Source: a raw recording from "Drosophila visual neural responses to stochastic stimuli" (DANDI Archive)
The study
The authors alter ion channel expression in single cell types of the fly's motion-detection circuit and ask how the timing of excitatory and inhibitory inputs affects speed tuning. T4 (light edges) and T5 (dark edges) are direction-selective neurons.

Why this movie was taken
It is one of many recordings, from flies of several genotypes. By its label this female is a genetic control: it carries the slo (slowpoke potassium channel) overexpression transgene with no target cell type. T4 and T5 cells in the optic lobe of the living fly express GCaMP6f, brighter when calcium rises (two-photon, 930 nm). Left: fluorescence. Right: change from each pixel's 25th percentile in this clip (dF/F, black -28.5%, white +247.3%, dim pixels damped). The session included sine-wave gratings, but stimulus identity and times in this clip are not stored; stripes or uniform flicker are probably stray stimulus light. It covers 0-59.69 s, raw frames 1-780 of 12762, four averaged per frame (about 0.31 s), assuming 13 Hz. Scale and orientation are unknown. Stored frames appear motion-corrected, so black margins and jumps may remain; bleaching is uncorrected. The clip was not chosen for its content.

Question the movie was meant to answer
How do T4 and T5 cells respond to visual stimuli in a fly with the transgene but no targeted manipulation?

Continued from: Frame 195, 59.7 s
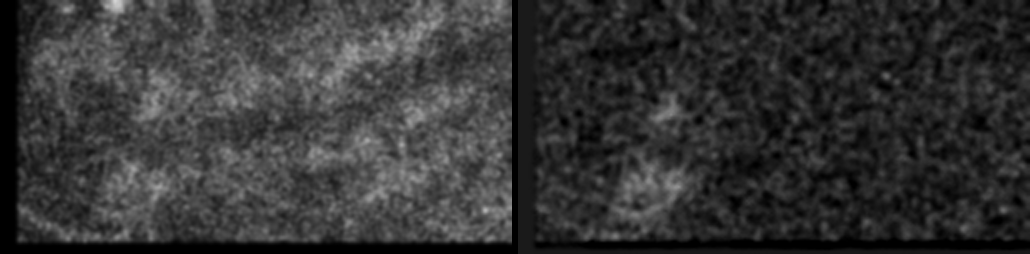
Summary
T4 and T5 cells compare excitation and inhibition from neighbouring points in visual space, so suitable motion depolarises them and opens calcium channels, which GCaMP6f reports. Here one corner of the neuropil fires within the first second (0.3–0.6 s), the arbors then stay near rest to about 8 s, and local patches respond at 8.0–11.1 s. Four sweeps follow. Two move inward from one end (11.4–12.6 and 23.4–24.9 s), and two move back toward that end (34.2–35.1 and 46.2–47.4 s). They begin about 11–12 s apart, with successive groups lit about 0.3 s apart. Most of each signal is lost within about 0.6 s, except for a tail of about 1.5 s after the third. This suggests brief drive to each column, followed by calcium clearance and indicator decay. Weaker, longer rises without a clear path appear at 25.5–29.2 s, 49.2–54 s and 57.5–59.7 s. Five other recordings of the study, with other genotypes among them, show sweeps with the same headings at nearly the same clip times, so a shared visual stimulus, probably a moving edge or bar, is far more likely than spontaneous waves.

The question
The movie answers it in part. T4/T5 cells in this untargeted control rest at low calcium (1.5–7.7 s), give strong local transients as motion probably crosses their retinotopic columns (12.6, 24.6, 34.5 and 46.5 s), and recover quickly (13.2, 25.2 and 47.7 s). Processes along two neighbouring strips respond selectively to opposite sweep directions: one site rose by about 210 and 180% in the inward sweeps but by only 15 and 39% in the return sweeps, and another by 18 and 8% against 233 and 87%. That is the pattern direction-selective terminals would give. Stimulus identities are not stored, so this remains an inference, and speed tuning cannot be derived. T4 and T5 are not separated, and one control fly cannot show whether the transgene alone alters responses.

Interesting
1. The inward and return sweeps use neighbouring strips over the middle of their paths and overlap toward the end where they start or finish. In other flies, lobula plate layers 1 and 2, which lie side by side, hold T4/T5 terminals for front-to-back and back-to-front motion [PMC5582866]; these strips may be such a pair. I am confident of the displacement and fairly confident of opposite preference, less so of the layers. Test: align to stimulus times, present bars in both directions, and image identified layers.

2. Two sweeps share each direction. They could be light and dark edges, driving T4 and T5 in the same layer, or repeats of one stimulus; this is a guess. Test: use T4- or T5-specific drivers with known edge polarity.

3. Adjacent bands sometimes light at apparently matching positions, but unequally (12.0, 46.8 and 59.7 s). They may share retinotopic input but differ in tuning or drive. I am moderately sure of the pairing. Test: volumetric imaging with a structural marker.

4. The whole field brightens by about a fifth at 8.0 s and by less near 57 s, in step with local activity. Weak calcium everywhere or a focal shift could cause it. My confidence is low. Test: add a calcium-insensitive reference fluorophore.

